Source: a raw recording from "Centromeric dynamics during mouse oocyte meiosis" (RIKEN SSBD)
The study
Confocal time-lapses of live mouse oocytes, on SUMO, PIAS ligases, Sgo2 and PP2A at centromeres, and on centromeric cohesion. Other recordings use Sgo2-/- oocytes, or a dominant-negative PIAS1 (C350S) fused to CENP-C.

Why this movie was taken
One Sgo2+/+ oocyte expressing mNeonGreen-CENP-C without the PIAS1 fusion, so probably a control for those conditions (inferred). It is one of two recordings in its session, probably consecutive parts. Left panel: maximum projection of 21 planes 1.2 µm apart; green, mNeonGreen-CENP-C (targets kinetochores); magenta, H2B-mCherry (chromosomes). Right panel: transmitted light, middle plane only. Field 30 µm, 0.068 µm per pixel. 243 frames, about 1.81 min apart, 0 to 437.5 min from the start of recording; the meiotic stage at the first frame is not recorded. Depth is lost in the projection, so spots may overlap. Whole-field jumps are probably microscope re-centring. Images are smoothed, gamma 0.8, with fixed contrast; bleaching is uncorrected. 21 frames are missing and black.

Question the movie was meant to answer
How do the chromosomes and their CENP-C-marked kinetochores move and rearrange over the recording, and does the transmitted-light view of the oocyte change?

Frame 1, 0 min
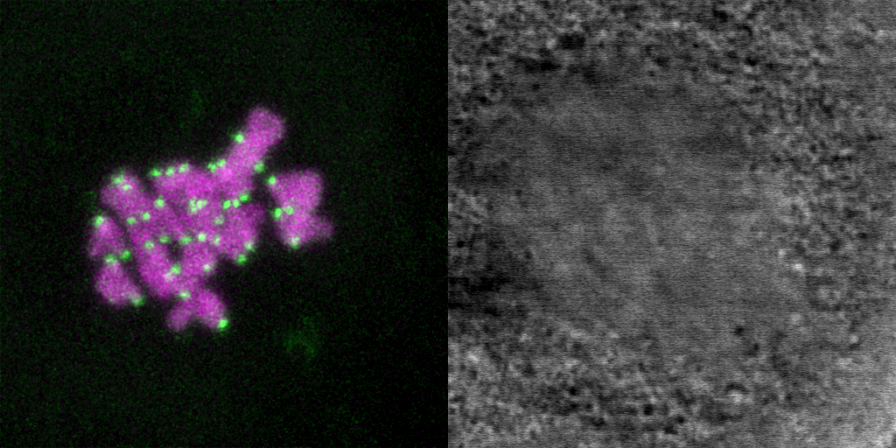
This is a mouse oocyte in meiosis, the division that halves the chromosome number. In meiosis I, homologous chromosomes are joined as 20 bivalents by crossovers and by cohesin along their arms. Each pair of sister kinetochores acts largely as one unit, and spindle microtubules pull homologues toward opposite poles. From other work, separase then cuts arm cohesin at anaphase I, while Sgo2 recruits PP2A to protect the centromeric cohesin that holds sisters together until meiosis II. CENP-C, at the base of the kinetochore, reports centromere position, and H2B reports the chromosome bodies. With Sgo2 present and no PIAS1 fusion, this oocyte probably shows the baseline for how centromeres move and stay cohesive.

The chromosomes are already condensed into thick, discrete bodies, clustered over about 16 µm, with some projecting from the group. CENP-C marks compact kinetochores scattered through the cluster, not aligned in a single plate. Some lie in close pairs, which could be sisters or neighbours overlapping in projection. Transmitted light shows a smooth zone from which the granular organelles are excluded, with no clear nuclear boundary or nucleolus, so the nuclear envelope has probably broken down. Prometaphase I seems likely, but a plate seen face-on or obliquely could look similar.

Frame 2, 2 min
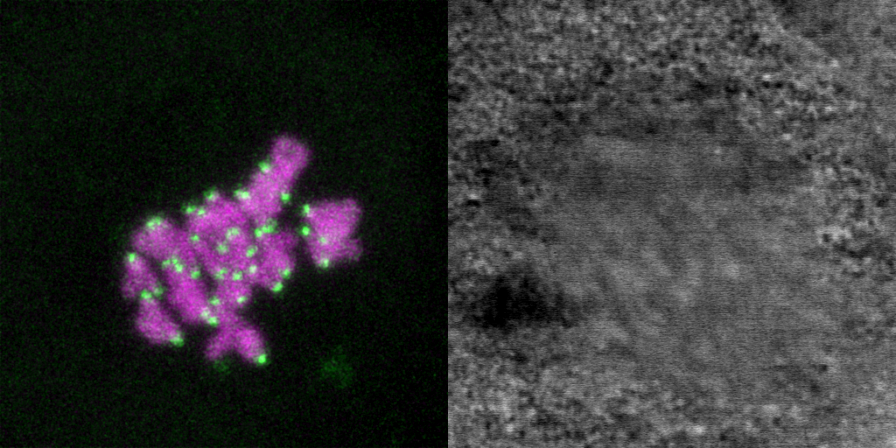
The bivalents keep their arrangement while individual kinetochores jostle locally, as expected if the chromosomes are held in a dynamic array of microtubules. The whole cluster is displaced by about 3 µm, but a faint patch of CENP-C haze in the cytoplasm moves with it, so this is re-centring or oocyte drift rather than chromosome transport.

Relative to their neighbours, some CENP-C spots shift by roughly half a micrometre. In the chromosome group set apart from the main mass, two kinetochores that were close together now lie farther apart, while another pair has drawn closer. Along the cluster edge, a row of three has become staggered. Such moves could reflect microtubules attaching, pulling and letting go, though a slight tilt of chromosomes in the projection could produce them too.

The cluster shows no progress toward a tight plate and no sign of anaphase. The organelle-free zone still surrounds the chromosomes without a visible nuclear boundary, so prometaphase I remains the likeliest stage.

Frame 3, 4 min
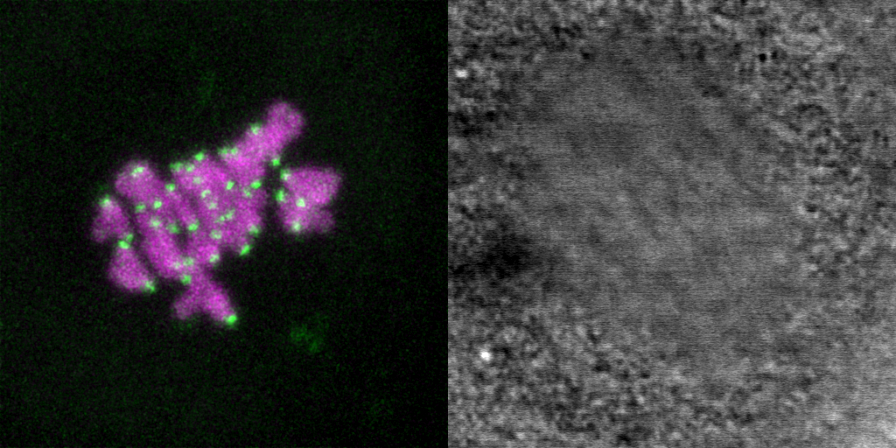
The bivalents mostly keep their neighbours while the whole group turns by roughly 5-10° in projection, with the kinetochores nearest the detached chromosome group lagging the ones at the far end. Beyond the shared drift, the far-end chromosomes move about 1 µm relative to that group. This could be the spindle or chromosome mass turning in the cytoplasm, but the whole oocyte may have rolled, since the cytoplasmic CENP-C haze shifts in roughly the same way.

Kinetochores inside the mass also rearrange. Near the base of the X-shaped bivalent, two that lay about 0.6 µm apart are now nearly twice as far apart, and several central ones have spread into a different pattern. Shifting microtubule attachments probably contribute, although a small tilt would also alter projected spacing.

The detached group has not joined the mass, no plate has formed, and homologues have not separated. The organelle-free zone persists without a visible nuclear boundary, still consistent with prometaphase I.

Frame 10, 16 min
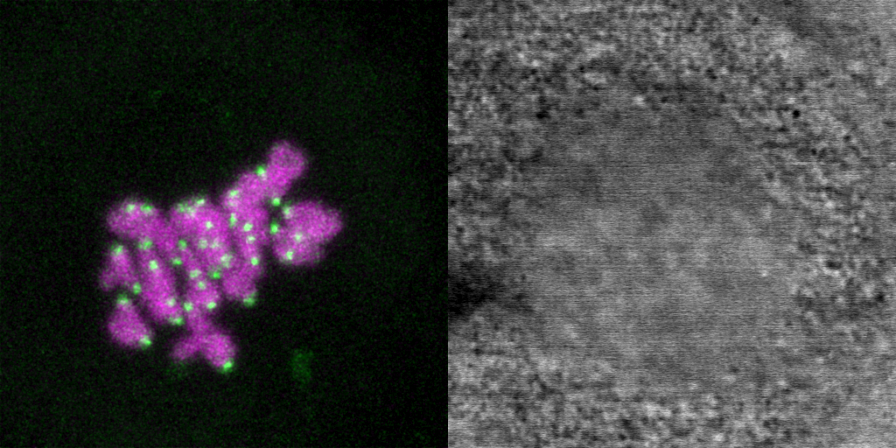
The oocyte is still arranging intact bivalents, with no sign of homologue separation. At the lower edge of the mass, away from the detached group, one chromosome body keeps a CENP-C kinetochore at each end, about 3 µm apart. Mouse chromosomes have near-terminal centromeres, so this is probably one bivalent, its homologues still linked through their arms.

Other kinetochores move more. A close CENP-C pair at an end of the mass opens to over 1 µm by 13 min, then partly closes, while its chromosome body shifts. Back-and-forth motion fits attachment and release of microtubules, though these spots could belong to different bivalents.

Between 14 and 16 min the mass changes outline and its gap to the detached group roughly halves. That group may be drawing nearer, but a tilt would explain several chromosomes shifting at once. No plate has formed, and the organelle-free zone still shows no nuclear boundary, so prometaphase I remains likely.

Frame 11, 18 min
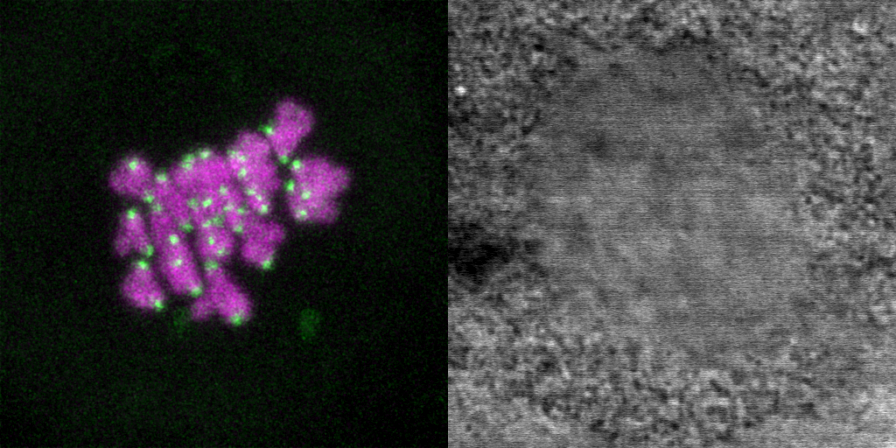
The oocyte's bivalents are shifting individually at the rim of the mass while homologues stay joined. Most of the 3 µm whole-group displacement is shared by the cytoplasmic CENP-C haze, so it is not chromosome transport. The chromosome projecting beside the detached group now stands clear of the mass, with two CENP-C kinetochores still about 2.3 µm apart, suggesting one intact bivalent. At the opposite end, two kinetochores separate from about 1 to 2 µm as a cleft opens between chromosome bodies. They probably belong to different bivalents pulled separately, although tilt could expose such gaps.

The detached group's four kinetochores lie on its mass-facing side, its arms pointing outward. In other mouse oocyte work, prometaphase I bivalents often sit around the spindle this way, so the group is probably spindle-associated. It has not closed its gap further, which weakens the earlier hint of approach. No plate or nuclear boundary is visible.

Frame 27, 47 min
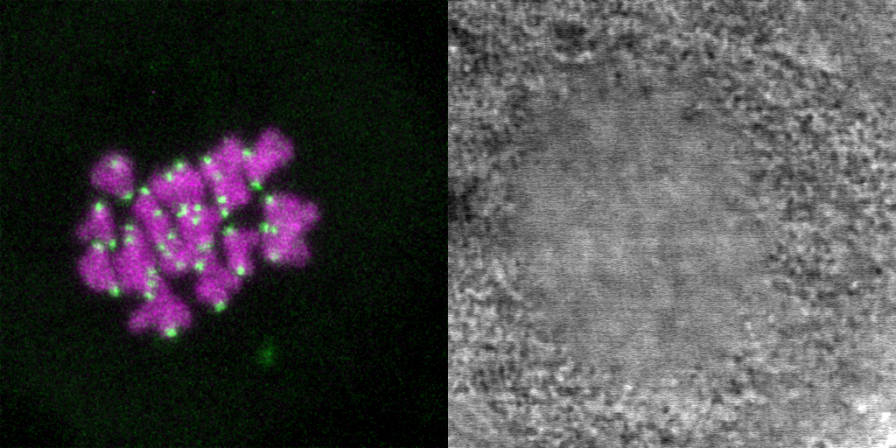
The oocyte keeps its homologues paired and shuffles bivalents locally without net congression. At least four rim bivalents hold their CENP-C pairs about 2-3 µm apart throughout, all tilted in nearly the same direction, and on both flanks the arms point outward. This probably marks the projected spindle axis, with bivalents lying around the spindle surface and homologous kinetochores pulled toward opposite poles, although microtubules are not labelled.

The detached group resolves by about 27 min into two bodies, each with two kinetochores, so it is probably two bivalents; they overlap again by 42 min. Its gap to the mass narrows around 33-38 min, then reopens to about 2 µm, an excursion rather than recruitment. Central kinetochores repeatedly regroup, perhaps as attachments are corrected, though tilt contributes.

The cluster remains about 16 µm across with no plate, still consistent with prometaphase I, and the organelle-free zone persists.

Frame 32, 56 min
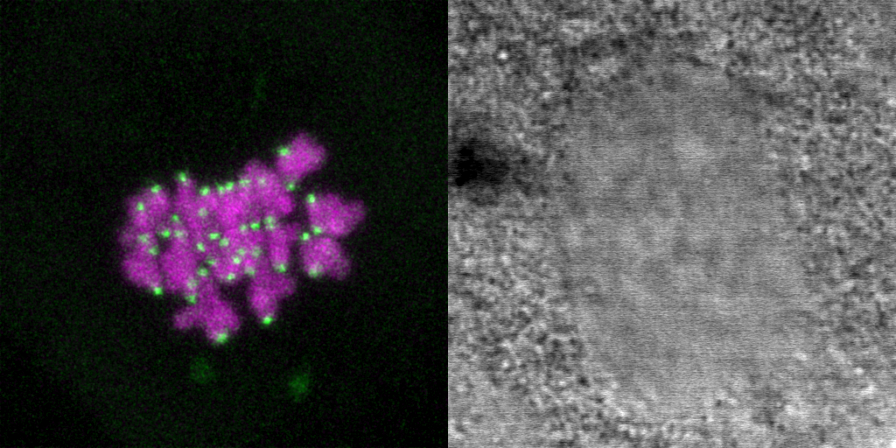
The oocyte is drawing some rim bivalents closer to the main mass, a possible first hint of congression, while homologues stay joined. The round bivalent set apart at the end opposite the detached group merges with its neighbours in projection by 54 min. Between 54 and 56 min a large bivalent near the projecting one also sinks inward, and several CENP-C kinetochores line up along that flank, with a looser row about 3 µm deeper. These rows could be homologous kinetochores facing opposite poles, but the pairs cannot be traced. In that last step the two CENP-C patches beyond the opposite flank move about 1 µm farther from the mass, so a roll or tilt, or movement of the patches themselves, could account for part of this rearrangement.

The detached group resolves again into two bodies with two kinetochores each, supporting two bivalents. Its gap narrows to about 1 µm, still within its earlier excursions. The organelle-free zone looks longer along the presumed spindle axis, perhaps because the spindle is elongating or the single plane has changed. The cluster still spans about 16 µm, with no plate.

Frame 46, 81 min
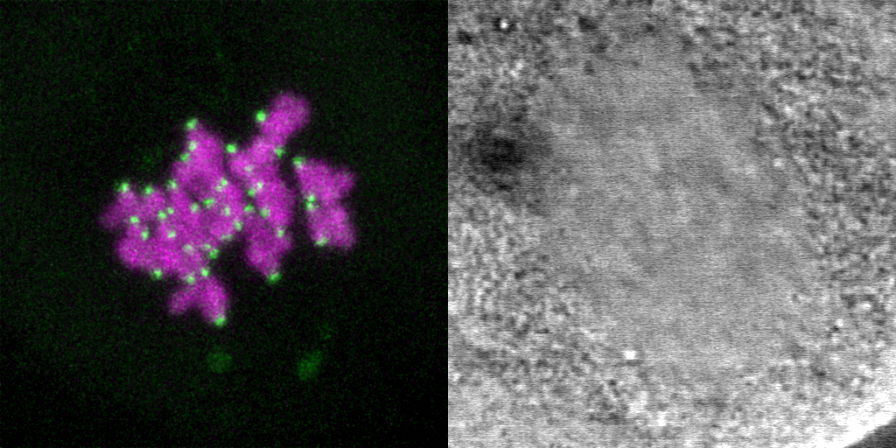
The oocyte has not built on the hint of congression at 56 min, because its bivalents spread out again while homologues stay joined. From about 65 to 72 min, kinetochores on one flank hold a smooth, outward-facing row. By 78 min one chromosome body bulges out of that row with a CENP-C kinetochore at its tip, and by 81 min it stands farther out, more than 1 µm beyond the motion shared by its neighbours. A kinetochore leading the chromosome fits a pull toward one presumed spindle pole, perhaps from unbalanced attachments, although tilt could exaggerate it.

Several rim bivalents still hold kinetochore pairs about 2.5-3 µm apart along nearly the same axis, so they are probably under tension. The detached group's two bodies overlap and resolve again but stay separate from the mass. The organelle-free zone persists, elongated along that axis, consistent with a spindle. An edge that is probably the oocyte surface enters the view, but drift makes this weak evidence for spindle migration. Prometaphase I remains likely.

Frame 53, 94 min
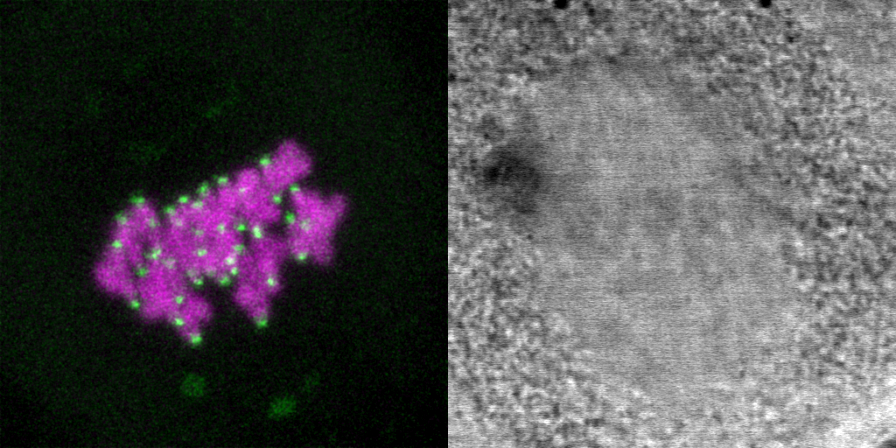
The oocyte pulls its bivalents into a more compact, band-like group, the clearest sign of congression so far. On the flank away from the cytoplasmic CENP-C patches, the chromosome that had bulged out draws back steadily from 81 min and no longer stands clear by 90 min. The flank's kinetochores then form a nearly straight, outward-facing row that persists to 94 min. Relative to the patches this flank moves inward by about 2-2.5 µm, while the tip of the projecting X-shaped chromosome opposite draws in by about 1 µm. Because the two flanks approach each other, drift cannot explain the change, and bivalents were probably drawn toward the spindle equator. The patches turn slightly the opposite way to the row, which argues against a simple in-plane rotation, but out-of-plane tilt could contribute.

Congression is incomplete: two lobes still project from the other flank, and central kinetochores remain scattered. The detached group's two bodies overlap again and lie nearer the mass, within earlier excursions. No homologue separation is evident, and the organelle-free zone persists, consistent with late prometaphase I.

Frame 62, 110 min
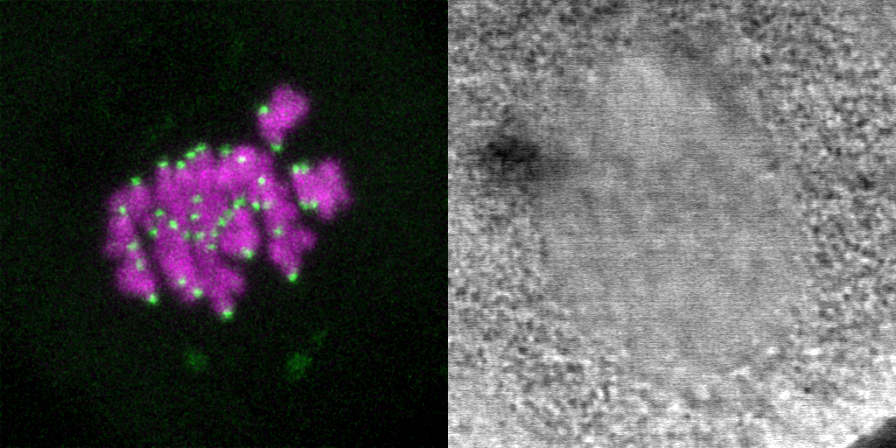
The oocyte does not hold the compact band of 94 min: its bivalents spread again while homologues stay joined, so "late prometaphase I" was premature. A round bivalent beside the detached group separates from the end of the mass between 99 and 105 min and stands clear by 110 min. Its two CENP-C kinetochores lie about 2.7 µm apart, and it has moved outward by over 1 µm relative to the cytoplasmic patches, so drift alone does not explain its separation.

Within the detached group, the four kinetochores settle by 105-110 min into two close pairs about 2.4 µm apart, probably two bivalents now oriented in parallel toward opposite poles.

In the main mass, a smooth outer row, a curved central row and kinetochores at the opposite tips now form rough tiers. A belt of bivalents around the spindle, seen obliquely, could produce this, as other mouse oocyte work describes for prometaphase I. The patches also rotate about 10°, so oocyte rolling probably contributes. The organelle-free zone persists.

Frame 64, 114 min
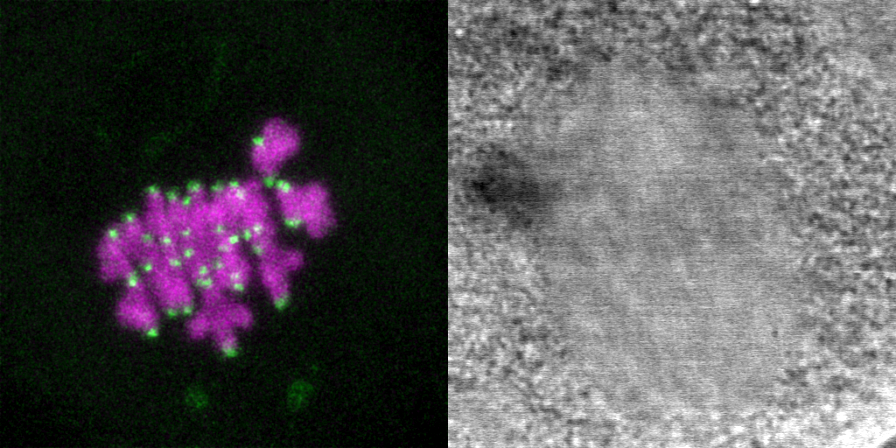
The oocyte still shifts individual bivalents while homologues stay joined. On the flank facing the cytoplasmic CENP-C patches, a cross-shaped chromosome comes to stand out between 112 and 114 min, with a kinetochore at its leading tip. The tip advances only about 0.6 µm beyond the chromosome mass as a whole, but over 1 µm beyond the kinetochores just beside it, which lag; its distance to the patches hardly changes. A pull toward one presumed pole on this bivalent, with its neighbours drawn the other way, would fit, and the side lobes fit arms splayed at a crossover. Its partner kinetochore cannot be identified, and one step this small could also come from tilt.

The detached group moves toward the round bivalent, and their nearest kinetochores go from about 1.6 to 0.8 µm apart. The group's two close pairs nearly overlap but remain about 2.5 µm apart along the axis, supporting two parallel bivalents under tension.

The outer row briefly bulges, then straightens, whereas the central curved row breaks up, so the tiers noted at 110 min were partly transient. With the organelle-free zone unchanged, prometaphase I remains likely.

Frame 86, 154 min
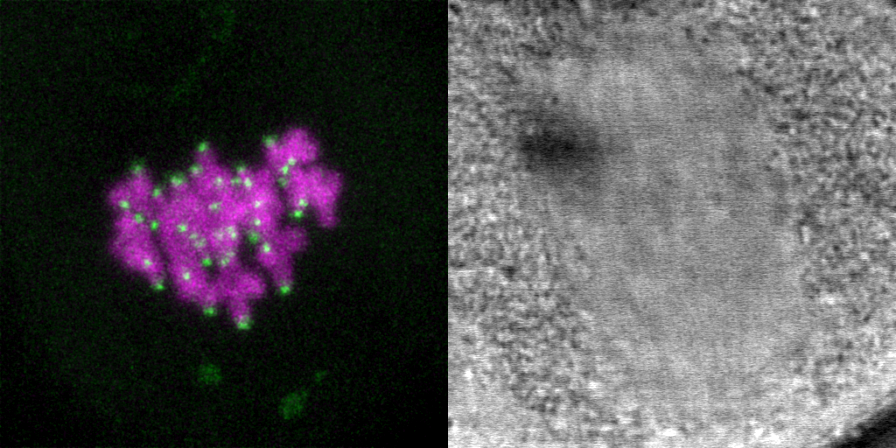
The oocyte keeps homologues joined while its spindle probably lengthens and individual bivalents make repeated excursions toward both presumed poles. The CENP-C patches beyond one flank and a faint curved CENP-C signal beyond the other move apart from about 20 to 24 µm. Lying at both ends of the presumed spindle axis, they may mark pole material, perhaps the acentriolar organising centres that form mouse oocyte poles [PMC4501430], although aggregates or autofluorescence are possible. Faint striations along that axis are visible by about 148 min.

The cross-shaped chromosome draws back level with its neighbours by 127-134 min. By 141 min it lies more than 3 µm nearer the patches, its kinetochore leading, and it has partly retreated by 154 min. It outruns the neighbouring rim kinetochore by about 2 µm, so a shared drift cannot explain the move. This strengthens the reading of unbalanced, changing microtubule pulls, although tilt and imperfect tracking between frames remain concerns. On the opposite flank another chromosome projects kinetochore-first by 127 min, flattens into the mass, then a tip projects again.

Around 121-127 min several bivalents lie as parallel, elongated bodies, consistent with tension along one axis, but this order does not last. The round bivalent now overlaps the detached group; contact in depth is uncertain. Prometaphase I still fits.

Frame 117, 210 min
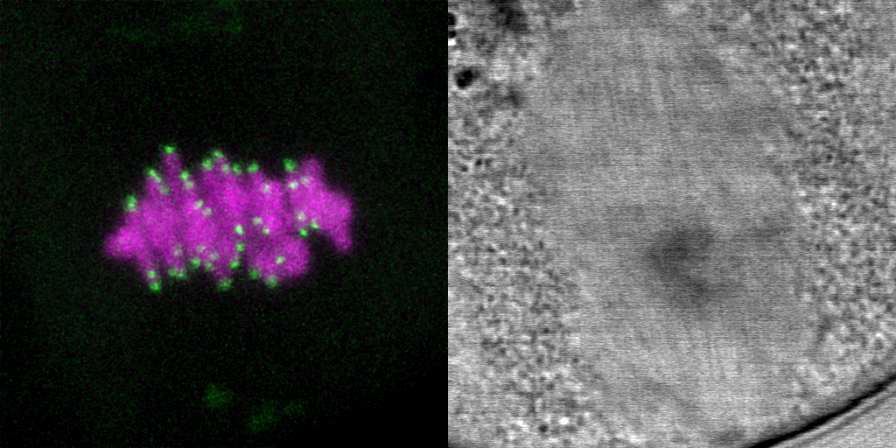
The oocyte now assembles a metaphase-like plate, with homologues still joined. The main change comes between 154 and 172 min. The chromosome projecting toward the CENP-C patches is drawn in, mostly after 163 min, and the group narrows along the presumed spindle axis from about 13 to 10 µm while keeping its breadth. Over the same minutes the CENP-C signals beyond the two flanks move apart from about 24 to 26 µm and then stay there, so the presumed spindle finishes lengthening as the plate forms. In other mouse oocyte work, this elongation is what stretches the homologues toward opposite poles [PMC12457643].

The band persists to 210 min, unlike the one at 94 min. By 192-210 min, bivalents lie as parallel, elongated bodies with many kinetochores along opposite flanks, as expected if homologues are pulled toward opposite poles while their arms remain linked. Fine striations in transmitted light, clearest from 181 min and crossing the plate's long axis, are probably spindle fibres, supporting the axis inferred earlier.

Alignment is still adjustable. On the flank away from the patches, a chromosome projects kinetochore-first, most at 192-201 min, then partly retreats. The formerly detached group now caps one end of the plate, though its gap reopens intermittently. Some kinetochores stay central, consistent with an oblique view. This is late prometaphase to metaphase I, without anaphase.

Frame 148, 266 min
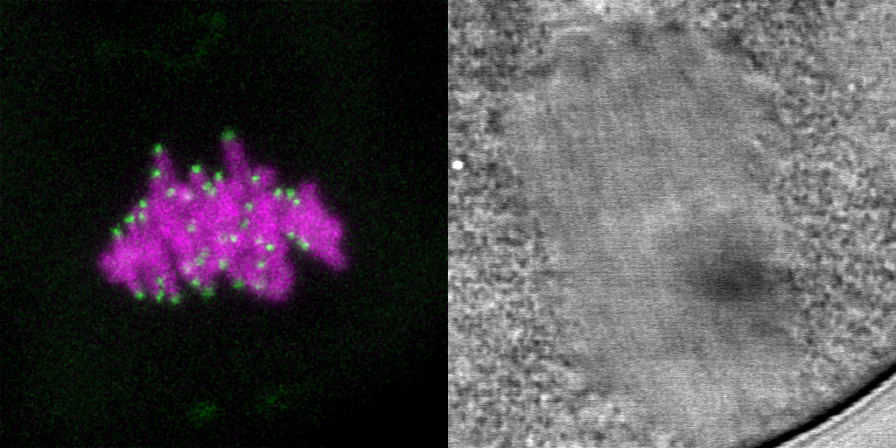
The oocyte keeps its plate for another 56 min, and its homologues stay joined while single bivalents leave the plate and return. At the end opposite the formerly detached group, chromosome fingers capped by CENP-C extend toward both presumed poles from 219 min. The two facing the CENP-C patches reach about 3-4 µm around 228-239 min and are drawn in by 257 min. The opposite finger persists but shortens by 266 min, as a second, more central one extends about 2.5 µm beside it. These staggered, kinetochore-led changes favour bivalent-by-bivalent microtubule pulling over tilt alone.

The largest single excursion is on the surface-facing flank, beside the end cap. There a round body moves out by about 1.3 µm between 253 and 259 min and stands clear of its neighbours at 259-262 min, a CENP-C site near its outer edge. By 266 min it is back among them, so this loss of alignment lasted only a few minutes. It is probably a bivalent seen partly end-on.

Beside the persistent finger, a side lobe without a kinetochore stands out at 239-248 min, probably arms splayed at a crossover in the same bivalent. Bivalents and spindle striations slant together around 228 min and later turn partly back, supporting their shared axis. Kinetochores remain on both flanks of the plate, so this is metaphase I-like with imperfect alignment, not anaphase.

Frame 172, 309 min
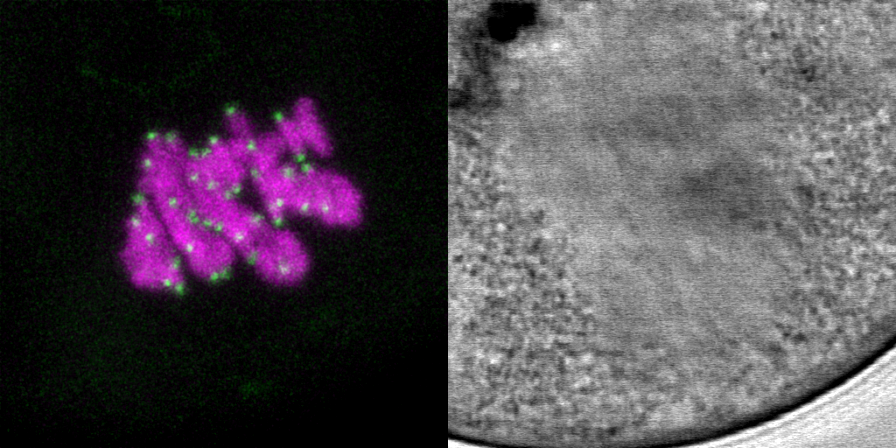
The oocyte keeps its homologues linked, but its metaphase I-like array now looks looser and more oblique. Between 266 and 295 min the chromosome group thickens along the spindle axis while keeping its roughly 16 µm breadth, and by 309 min long clefts separate slanted, parallel bivalents. Their elongation still fits tension toward opposite poles, but CENP-C kinetochores lie on both flanks and in a central row, so no two homologue sets have parted.

The plate, the spindle striations and the CENP-C signals on opposite sides all turn the same way by roughly 10°, and those opposite signals draw closer in projection, from about 25 to 22.5 µm. If they mark the poles, the spindle has probably turned and tipped out of the image plane, alone or with the whole oocyte. Tilt may therefore account for much of the apparent loosening.

Individual bivalents also move: the finger at the plate's end, still extended at 295 min, is nearly flush by 309 min, and the central one shortens. At the opposite end, a forked chromosome becomes distinct, its arms outward and two kinetochore sites about 3 µm apart on its inner side, probably a bivalent lying at the spindle's edge.

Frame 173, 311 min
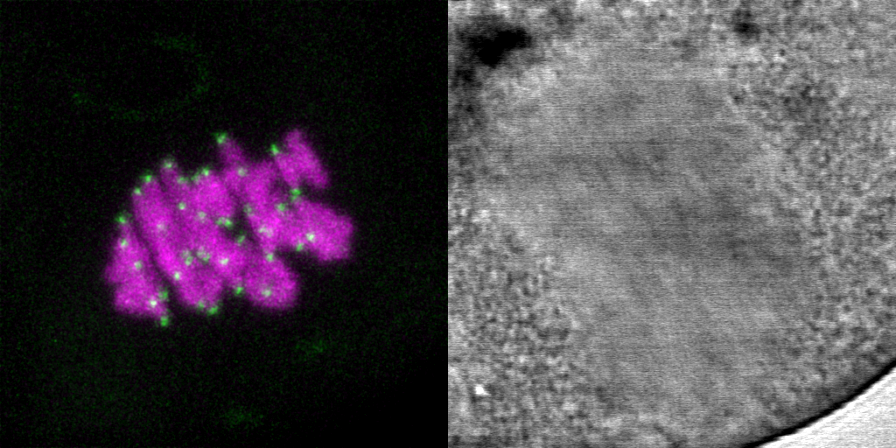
The oocyte makes small adjustments among bivalents that remain intact and stretched. The chromosomes, cytoplasmic CENP-C patches and oocyte edge shift together by about 2 µm, so most of the displacement is drift or re-centring.

Beyond that shift, the forked bivalent moves about half a micrometre while its two kinetochore sites stay roughly 3 µm apart. This supports reading it as one linked bivalent, moving as a unit under balanced tension.

At the opposite end, on one flank, a kinetochore on a long bivalent draws inward by roughly 1 µm. Its neighbour's CENP-C-capped tip now stands clear, so their overlap resolves into two fingers. On the other flank there, two kinetochores spread from about 0.9 to 1.4 µm. Unequal microtubule pulls are likely, but one step cannot exclude tilt.

Kinetochores still occupy both flanks and the centre, so the array remains metaphase I-like without anaphase.

